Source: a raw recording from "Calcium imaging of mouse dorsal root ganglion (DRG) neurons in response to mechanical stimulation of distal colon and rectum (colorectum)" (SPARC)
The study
The authors record calcium signals in mouse dorsal root ganglia (DRG) to find which neurons serving the distal colon and rectum respond to mechanical and chemical stimuli, and where they lie. Colorectum, spinal nerves and ganglia are kept connected ex vivo in 32–34°C Krebs solution.

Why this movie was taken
It is one of many recordings across ganglia, mice and stimuli, not chosen for what it shows. It films the L5 ganglion of mouse 20200907 (saline group); the file name indicates graded colorectal distension (15 to 60 mmHg). "Lyr3" probably means a third focal layer. VGLUT2 neurons express GCaMP6f (brighter when calcium rises); only a small share of a ganglion's neurons serve the colon. Widefield. Left: fluorescence, reduced in size. Right: same field, aligned, showing each spot's rise over baseline relative to its surroundings (black none, white 6%), lightly smoothed; it hides field-wide changes, and focus shifts, movement or debris can light it up. Rings or crescents are probably dust. The 175 frames are one in 7 of 1225, so brief events can be missed. No time stamps (complete recordings last about 30 to 35 s); stimulus onsets and scale are not recorded.

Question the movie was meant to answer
Do any neurons in this ganglion change their calcium signal during colorectal distension, and if so where and when?

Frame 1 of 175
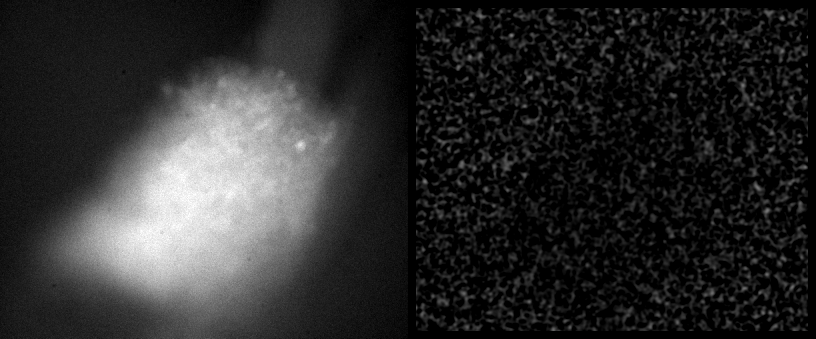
The L5 ganglion houses the cell bodies of sensory neurons whose single axon splits, one branch running out to the periphery and the other into the spinal cord. In the colorectal afferents among them, stretch of the gut wall opens mechanosensitive channels in the endings; if that depolarization triggers spikes, they travel along the nerve and can invade the soma, where voltage-gated calcium channels open and GCaMP6f brightens. Distension therefore tests which somata receive spikes from the colon. Few should respond, because in mice most L5 neurons serve hindlimb skin and muscle: in a closely matching preparation only 7 of 791 colorectal afferents lay in L5, against about 91% in L6 (PMC6513768).

At this moment the ganglion appears quiet. GCaMP6f fluorescence fills it, with rounded somata resolved mainly toward the end where a dim nerve or root trunk attaches; the rest blurs together as light from stacked, out-of-focus neurons. One soma-sized spot near that end's margin is much brighter than its neighbours, but this is standing brightness: it could reflect high expression, raised resting calcium or an unhealthy cell, and is not evidence of firing. On the rise-over-baseline map that soma is a faint patch barely above coarse grain, which covers tissue and dark surroundings alike. No neuron yet stands out as active.

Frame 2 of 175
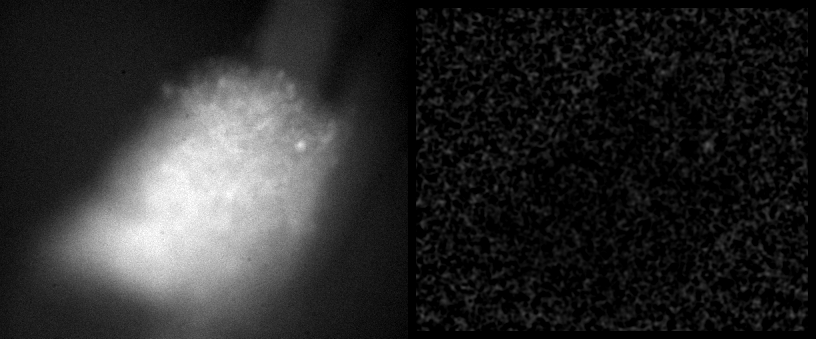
The ganglion remains essentially quiet, with one possible exception: the very bright soma near the margin at the nerve end. It still sits slightly above its baseline as a faint, soma-sized patch on the rise map, while the neurons around it stay within the grain. The patch is clearer now only because the surrounding grain has fallen; its own level is unchanged, so this is not evidence of a new calcium rise.

If the elevation is real, the cell may have entered the recording with slightly raised calcium, perhaps from ongoing firing or the tail of an earlier transient. Bleaching or a small focus shift could also produce it, since a bright cell against dimmer tissue exaggerates both. No other soma has joined it, so there is no sign yet of a distension response.

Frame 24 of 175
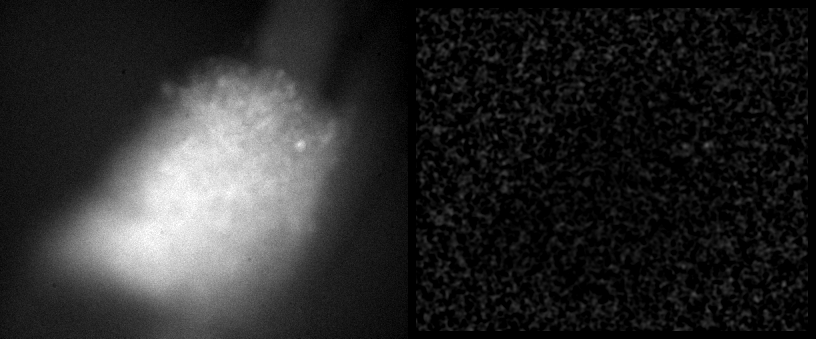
Most of the ganglion stays quiet over these roughly four seconds (if the whole recording lasts 30–35 s), but a second neuron has probably started to show small calcium rises. On the rise map, a faint soma-sized patch appears beside the very bright soma, on the side toward the ganglion's interior. It first stood out for about two samples near frame 14, sank into the grain, and is now back at the same place and at about the same strength, a few percent above baseline. Random grain should rarely pick one soma-sized site twice, although two weak events are still thin evidence.

In a closely matching preparation, a single action potential raised somatic GCaMP6f by more than 3% (PMC6513768), so one or a few spikes invading this soma would be enough for each rise. The bright soma's small elevation weakened and then recovered slightly. That waxing and waning argues against steady bleaching as the whole explanation; weak firing, noise or slight tissue movement could all produce it. Without a known pressure onset, neither cell can yet be tied to distension.

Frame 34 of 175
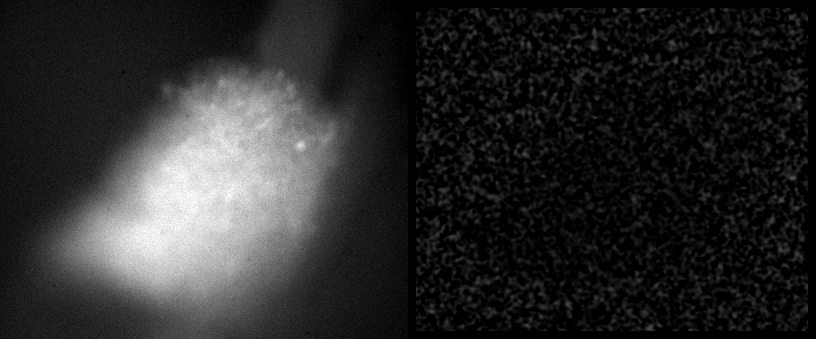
The ganglion has settled back to quiet, and the possible second neuron did not go on to respond. Its faint patch beside the very bright soma was lost in the grain within about half a second and has stayed away for more than a second since. The bright soma's own small elevation has only wavered, still lying slightly above the grain about 0.2 s ago and weakening now. It is separate from the interior neighbour's brief rises, because it persists while the neighbour is flat.

A soma receiving a sustained spike train from a stretched colon would be expected to accumulate calcium and keep GCaMP6f raised, and neither cell shows a new lasting rise. The neighbour's rise at frame 24 therefore looks like one or a few spikes that the cell cleared, with noise not yet excluded. No other soma rises, so either the pressure step has not yet come or it is not driving visible neurons in this focal layer.

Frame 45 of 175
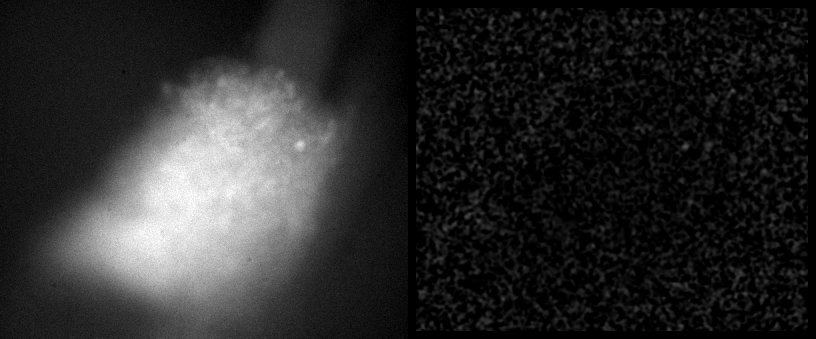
The neuron beside the very bright soma, on its interior side, is probably firing occasionally. Its small patch stood out from the grain about a second ago, was lost, and is now back at the same place and at about the same strength. This is where faint patches appeared before and at frame 24, and random noise should not keep choosing one soma-sized site.

Isolated spikes invading the soma could produce this. In a closely matching preparation one action potential lifted somatic GCaMP6f by a little over 3%, and the signal returned to baseline within 1–2 s (PMC6513768); here the small rises sink below the grain sooner, which needs only partial decay. The cell is not distinct in raw fluorescence. The bright soma is also faintly elevated now, so slight tissue movement affecting both remains possible. Other neurons stay within the grain, and intermittent activity in one cell could be spontaneous rather than driven by distension.

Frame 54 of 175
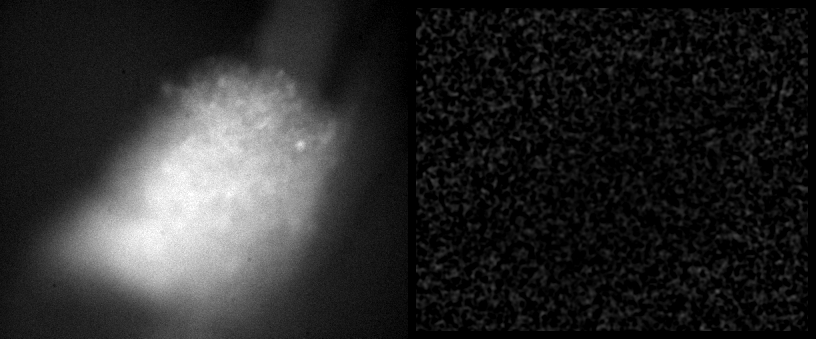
The interior neighbour had one more weak calcium rise, and the ganglion is now quiet. The patch present at frame 45 sank into the grain within about half a second. The very bright soma then stood out faintly on its own for two or three samples. As it faded, the neighbour's patch flickered back for about two samples, weaker than before, and was lost again.

Because the two cells were raised at different moments, one shared tissue movement or focus shift explains them less well. Sparse spiking in the neighbour, with calcium pumped out and buffered between spikes, fits better. This latest rise is barely above the flicker, though, and noise or slight motion at the edge of a bright cell remains a possible alternative.

Neither cell shows the sustained or stepwise rise that a maintained stretch might drive in a slowly adapting colonic afferent, and no other soma has joined them. No distension response is evident yet.

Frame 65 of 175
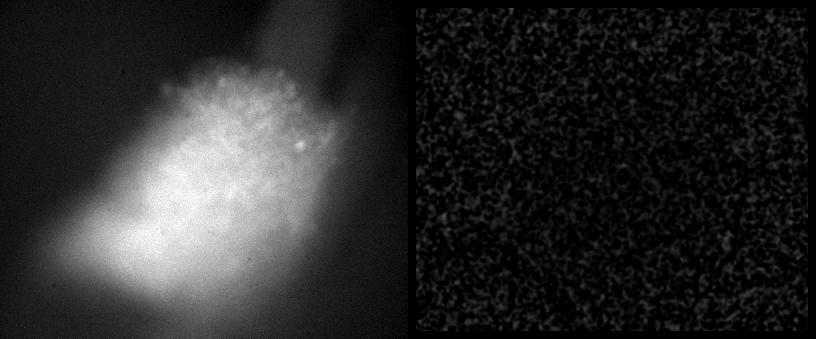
The interior neighbour of the very bright soma had another small calcium rise and has since fallen silent. Its patch stood out for about two samples near frame 60, at the same place and strength as its earlier rises, then sank into the grain within about half a second. The bright soma keeps its standing brightness in raw fluorescence but was fading on the rise map as the neighbour rose, which further weakens a shared movement or focus shift.

One or a few spikes every second or two would fit this repeated, similar-sized signal. The strongest flicker elsewhere is no greater over the ganglion than over the dark surroundings, where there are no somata, so it is detector noise rather than scattered firing. That does not prove that all colonic afferents here are silent: out-of-focus light from stacked neurons dilutes each soma's fractional rise, so one or two spikes could go undetected. A sustained train in a focused soma should be easier to see. Either the colon is not yet distended enough, or few or no other neurons in this layer serve it.

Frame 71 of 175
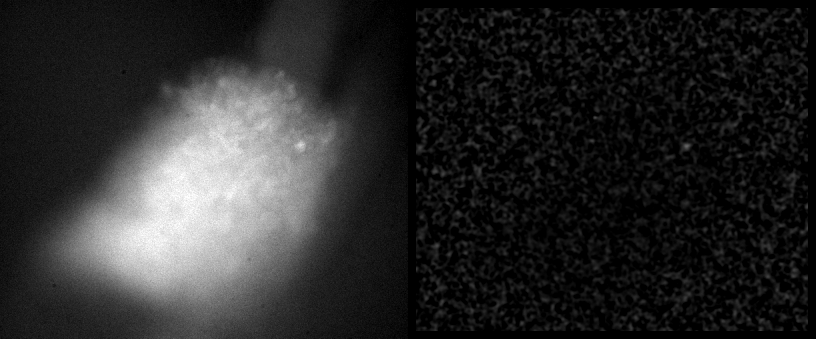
The interior neighbour of the very bright soma is now showing its most convincing calcium rise so far. After the silence at frame 65, its soma-sized patch emerged from the grain, held the same place for about five consecutive samples (close to a second), was strongest one sample ago and is now weaker. The bright soma has not visibly risen with it, so shared movement or focus drift is less likely, and the noise explanation I kept open at frame 54 loses ground.

A short burst or several spaced spikes invading the soma would fit: calcium enters faster than it is cleared, then GCaMP6f dims as firing slows. The rise is still only a few percent, perhaps diluted by light from neurons above and below.

Because this site has flickered before, the neuron could be spontaneously active, or it could be a colonic afferent driven harder by increasing stretch. Without pressure timing these cannot be separated, and no other neuron has clearly joined it.

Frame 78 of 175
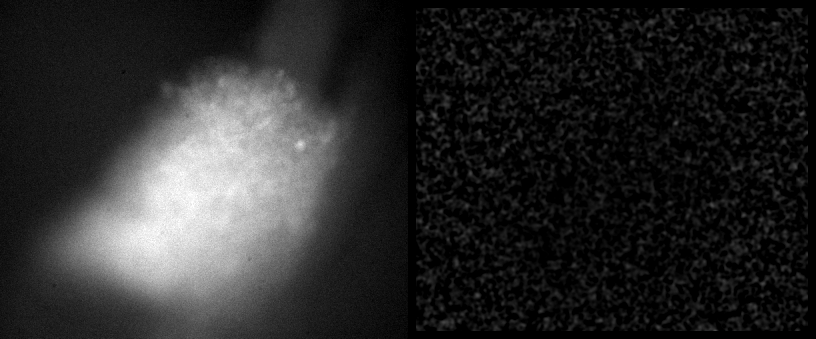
The interior neighbour's calcium rise has ended, and the ganglion has been quiet for more than a second. Its patch, already weakening at frame 71, is lost in the grain by the next sample (about 0.2 s later) and does not return. Spikes had probably stopped or become sparse by then, letting pumps and buffers bring calcium back down. Because the rise was so small, even partial decay would hide it, so the disappearance does not measure how fast the cell clears calcium.

The neuron is therefore not building the sustained signal expected of a slowly adapting stretch afferent under maintained pressure. A brief burst from a rapidly adapting afferent, or spontaneous firing, would still fit. A faint speck on the rise map a short way from this cell, toward the nerve end, appears only in the current sample and is no more than flicker. The very bright soma keeps its standing brightness without rising, and no other neuron responds.

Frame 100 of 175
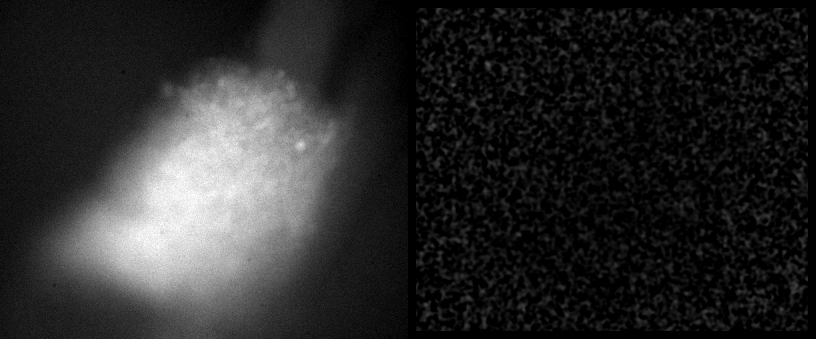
The interior neighbour of the very bright soma fired at least twice more over these roughly four seconds, and is now quiet. Soon after frame 78 its soma-sized patch reappeared at the same site for about two samples, sank, and returned slightly stronger within a second. After roughly two quiet seconds, a third and weaker rise came and went just before the present sample. The bright soma did not rise with any of them.

Recurrence at one site, with similar small sizes and pauses of about one to two seconds, favours a real cell that fires a few spikes at a time and clears the calcium between them. The lack of growth looks more like sparse ongoing discharge than a response climbing with pressure, though brief bursts from a rapidly adapting afferent remain possible without pressure timing.

No other soma stands out, and more than half the recording has passed. If distension has already begun, it has not recruited a visible group of neurons in this focal layer.

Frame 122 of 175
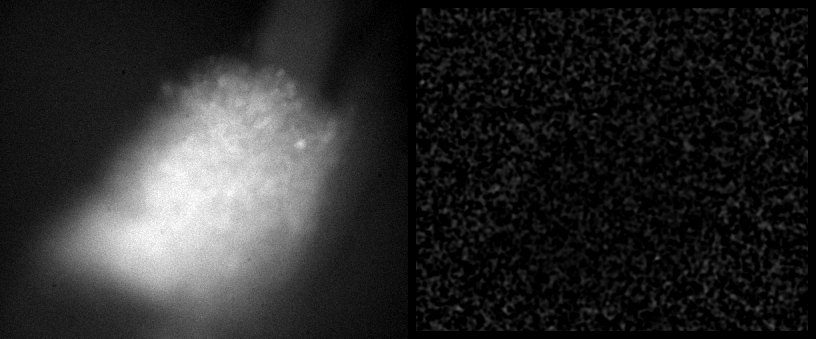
The interior neighbour of the very bright soma has now fired its clearest burst, strong enough to make this a real active neuron rather than chance flicker. Soon after frame 100 its calcium jumped within about 0.4 s to roughly twice its earlier rises. It stayed high for more than a second while climbing further, dipped, and peaked again before sinking close to the grain, about two seconds after onset. About a second later a smaller rise followed, comparable to its earlier ones, and this is fading now. The bright soma did not rise with it, which argues against a shared movement or focus shift.

The plateau with several peaks suggests a train of spikes close enough for calcium to summate. In a closely matching preparation, somatic GCaMP6f signals pile up once firing exceeds about one spike every two seconds (PMC6513768).

The larger size weakens my frame 100 preference for sparse spontaneous firing: a new pressure step could have driven a colonic afferent harder. A larger spontaneous burst fits equally well, since pressure timing is unknown and no other neuron joined in.

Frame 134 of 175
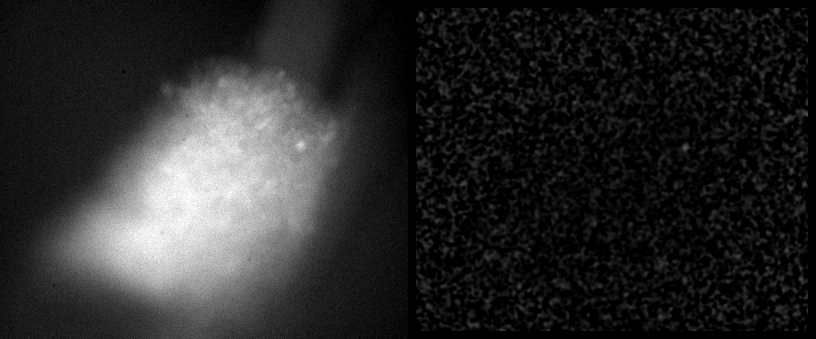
The interior neighbour of the very bright soma has fired again, producing its largest calcium transient yet. On the rise map its soma-sized patch grew from barely visible to near the top of the 6% scale within about a second, dropped by roughly half, brightened slightly again, and is now a faint remnant. The bright soma did not rise with it, so a shared focus shift is unlikely.

The uneven decline suggests at least two bursts of spikes: a strong one drove calcium in faster than the cell could clear it, and a weaker one probably topped it up before clearance won.

Two strong transients within a few seconds, after weaker activity, make the "equally well" I gave to spontaneous firing at frame 122 a little too generous: rising distension could now be driving a colonic afferent in bursts. Contractions of the stretched colon are a weaker candidate, because the bath in a closely matching preparation contained nifedipine (PMC6513768), which relaxes gut muscle. A change in ongoing spontaneous bursting remains possible without a pressure trace. No other neuron joins in, so any response here is confined to one visible cell.

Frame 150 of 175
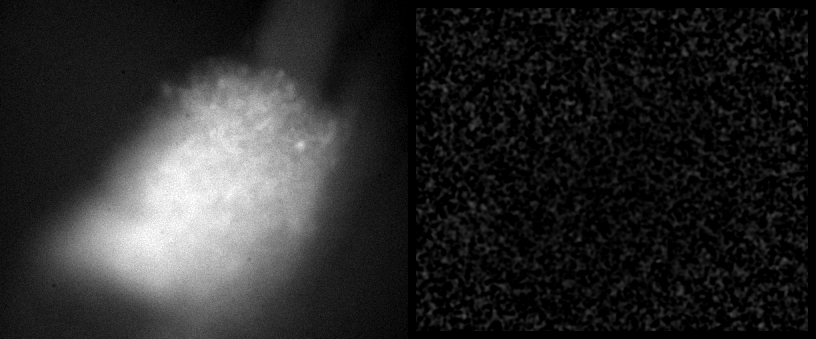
The interior neighbour of the very bright soma fired another strong burst before its calcium had clearly returned to baseline, then fell silent. Its patch had almost reached the grain when it brightened again over about a second into a compact, soma-sized spot. The spot dipped and peaked a second time about half a second later, at similar strength, then collapsed into the grain within about half a second and has stayed lost for nearly a second. "Before clearance won" in my frame 134 note was therefore premature, because renewed spiking reloaded the soma just as pumps and buffers were finishing.

Repeated surges close together fit clustered bursting better than isolated spikes. A colonic afferent excited by rising pressure could fire this way, but so could an intrinsically bursting or irritated neuron. The return to silence argues against a sustained slowly adapting discharge at this moment. The very bright soma did not rise with it, and a brief speck elsewhere lay outside the ganglion, so the activity remains confined to one visible neuron.

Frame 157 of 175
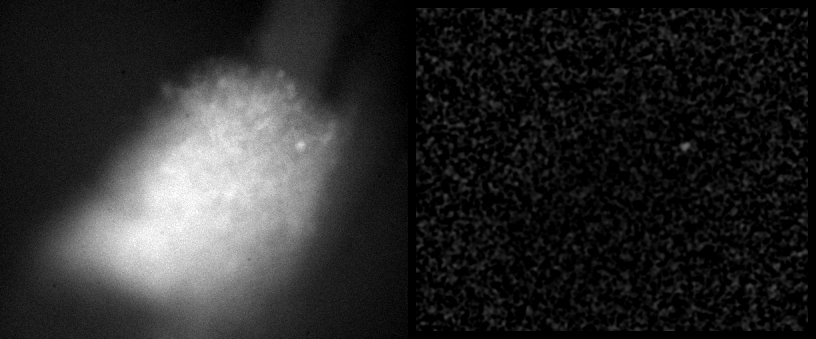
The interior neighbour of the very bright soma is firing again, so the silence at frame 150 was a pause of little more than a second. Its soma-sized patch first returned weakly for two or three neighbouring samples and was lost in the grain within about 0.4 s. It then reappeared abruptly at the same site, going from indistinguishable to a compact spot approaching half of the 6% scale between the last two samples (about 0.2 s).

One or a few spikes probably caused the small first rise, which the cell cleared. The second rise is as steep as the onset of the strong burst soon after frame 100, suggesting several spikes packed closely enough to load calcium almost at once. Whether the burst will continue cannot be judged yet.

The pauses between this neuron's bursts have stayed irregular, from almost none to about a second, rather than steadily shortening. Frequent strong bursts since shortly after frame 100 suggest a more excitable or more strongly driven neuron. That fits a colonic afferent under increasing distension, but intrinsic bursting is not excluded. The bright soma and the rest of the ganglion show no matching rise.

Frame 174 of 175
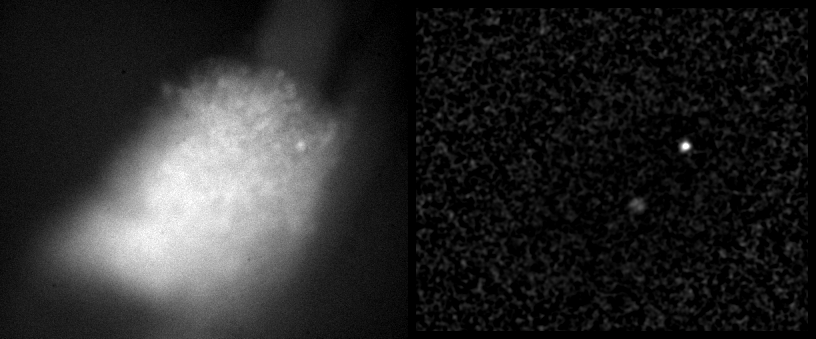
The interior neighbour of the very bright soma has fired its strongest burst of the recording, and a second neuron may now have joined it. The burst that began at frame 157 peaked in the next sample and stayed well above the grain for about a second; its calcium was then cleared, leaving no trace by about 1.3 s. Renewed spiking then loaded the soma in an uneven climb lasting nearly two seconds. The spot has reached the top of the 6% scale, and in unsmoothed fluorescence the cell is about 13% above its quiet level. A climb that long needs sustained or accelerating firing rather than one short volley. The standing bright soma stayed flat, which argues against a focus shift.

Towards the middle of the ganglion, farther from the nerve end, a broader, dimmer patch has appeared within the last half second. It could be a larger soma or one below focus, blurred by scatter; brief debris is not excluded.

If it is a neuron, firing in the same two seconds is compatible with a shared drive such as a higher pressure step, which would slightly weaken my intrinsic-bursting alternative. It lags the first cell's climb by more than a second, though, so coincidence remains possible. No pressure trace exists and the recording is ending.

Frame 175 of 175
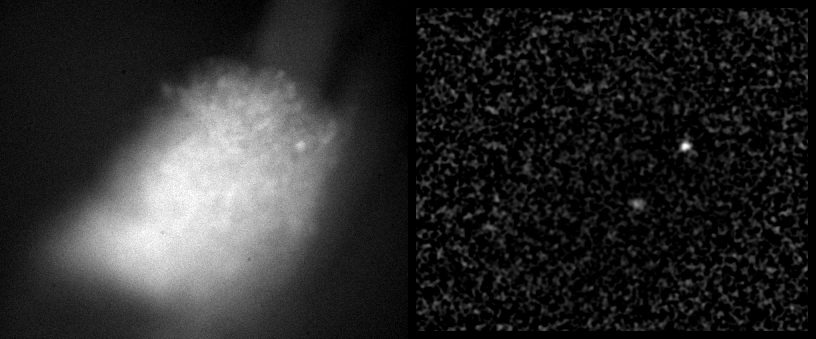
The recording ends with the interior neighbour of the very bright soma still loaded with calcium, and with the possible second neuron toward the middle of the ganglion still brightening. The first cell's spot is slightly smaller and dimmer than one sample (about 0.2 s) ago, so its firing may be slowing and clearance gaining. The whole map is grainier in this final sample, outside the ganglion as well, so that small drop is uncertain.

The second patch has kept its place while growing stronger over about three samples, to roughly 4% above its surroundings in raw fluorescence. That makes passing debris or noise less likely, and suggests calcium was still entering a cell when filming stopped. It has been seen too briefly to confirm a neuron or show whether its calcium will clear.

At least one L5 neuron therefore changed its calcium signal: small, scattered rises through the first part, then strong repeated bursts from soon after frame 100. The increase fits a colonic afferent recruited by rising distension, but activity from early on also fits ongoing firing that intensified, and without the pressure trace the link remains a guess. No wider group of neurons in this focal layer visibly responded.

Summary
Stretch of the colorectal wall can excite sensory endings. Spikes travel along the nerve and may invade a DRG soma, where calcium enters and GCaMP6f brightens until the calcium is cleared. Times below are estimates that assume a 30–35 s recording.

Most L5 neurons stayed within the noise throughout. One neuron, just interior to a soma of high standing brightness, was intermittently active from early on. It gave small rises of a few percent near frames 14, 24, 39, 45, 52, 60, 70, 82 and 87 (about 2–17 s), usually one to three seconds apart. Each is individually weak, but no other ganglion site apart from the drifting bright soma showed such recurrence. In a closely matching preparation one action potential raised somatic GCaMP6f by more than 3% (PMC6513768), so these may be single spikes or short groups. From about frame 104 (18–21 s) it fired much harder, with bursts peaking near frames 109, 128, 140–143 and 158 and smaller rises between. The calcium often summated for one to two seconds and was not always cleared between bursts. It ended with its largest transient, at frame 174, which reached the top of the map's 6% scale (about 13% above its quiet level in unsmoothed fluorescence). In the last half second a dimmer patch appeared toward the middle of the ganglion and was still brightening at the end, possibly a second neuron.

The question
The movie answers this partly. At least one neuron changed its calcium signal: the interior neighbour of the very bright soma, near the margin at the nerve end. Frame 45 shows one of the early small rises, frame 78 silence, frame 134 the remnant of a clear transient, and frame 174 the strongest activity. Frame 175 also shows the possible second neuron, seen too briefly to confirm. The "when" is sparsely from the first few seconds and strongly in the last two-fifths. Whether distension caused it is not answered, because pressure onsets are missing. Later, larger bursts fit a recruited colonic afferent, and the few L5 colorectal afferents found in earlier work were all of the high-threshold muscular type (PMC6513768). Early activity fits ongoing firing instead, or in addition. In the companion recording of this ganglion labelled layer 2, the same site shows only a few small rises and no late build-up, so the growth was not reproduced there, although the focus differed. Cells out of focus, or firing only a few spikes, could have been missed.

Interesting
1. The active neuron went from small, scattered rises to clustered bursts rather than one steady plateau. This could reflect a high-threshold afferent recruited on top of ongoing discharge, a rapidly adapting afferent, or intrinsic bursting. Colonic contractions are less likely if, as in the matching preparation, the bath contained nifedipine (PMC6513768). I am confident of the late bursts and fairly confident of the early rises, but not of their cause. Aligning full-rate traces with pressure, repeating the steps in one focal plane, recording without distension, and cutting or anaesthetizing the colonic nerve supply would help separate these.

2. The patch toward the middle of the ganglion rose during the strongest burst, more than a second after that burst began to climb. Shared peripheral drive could explain this, as could coincidence, coupling between cells, or an artefact. Confidence is low. Longer recording focused on that site, repeated distension, and retrograde labelling from the colon would test it.

3. The very bright soma showed no clear transient while its neighbour fired, and its signal drifted down by 2–3% relative to its surroundings over the recording, as bleaching or a slight focus drift would produce. It could be a high expresser, a cell with raised resting calcium, or a damaged one. The standing brightness is certain; its meaning is not. A ratiometric calcium dye, a viability stain and electrical nerve stimulation would distinguish these.

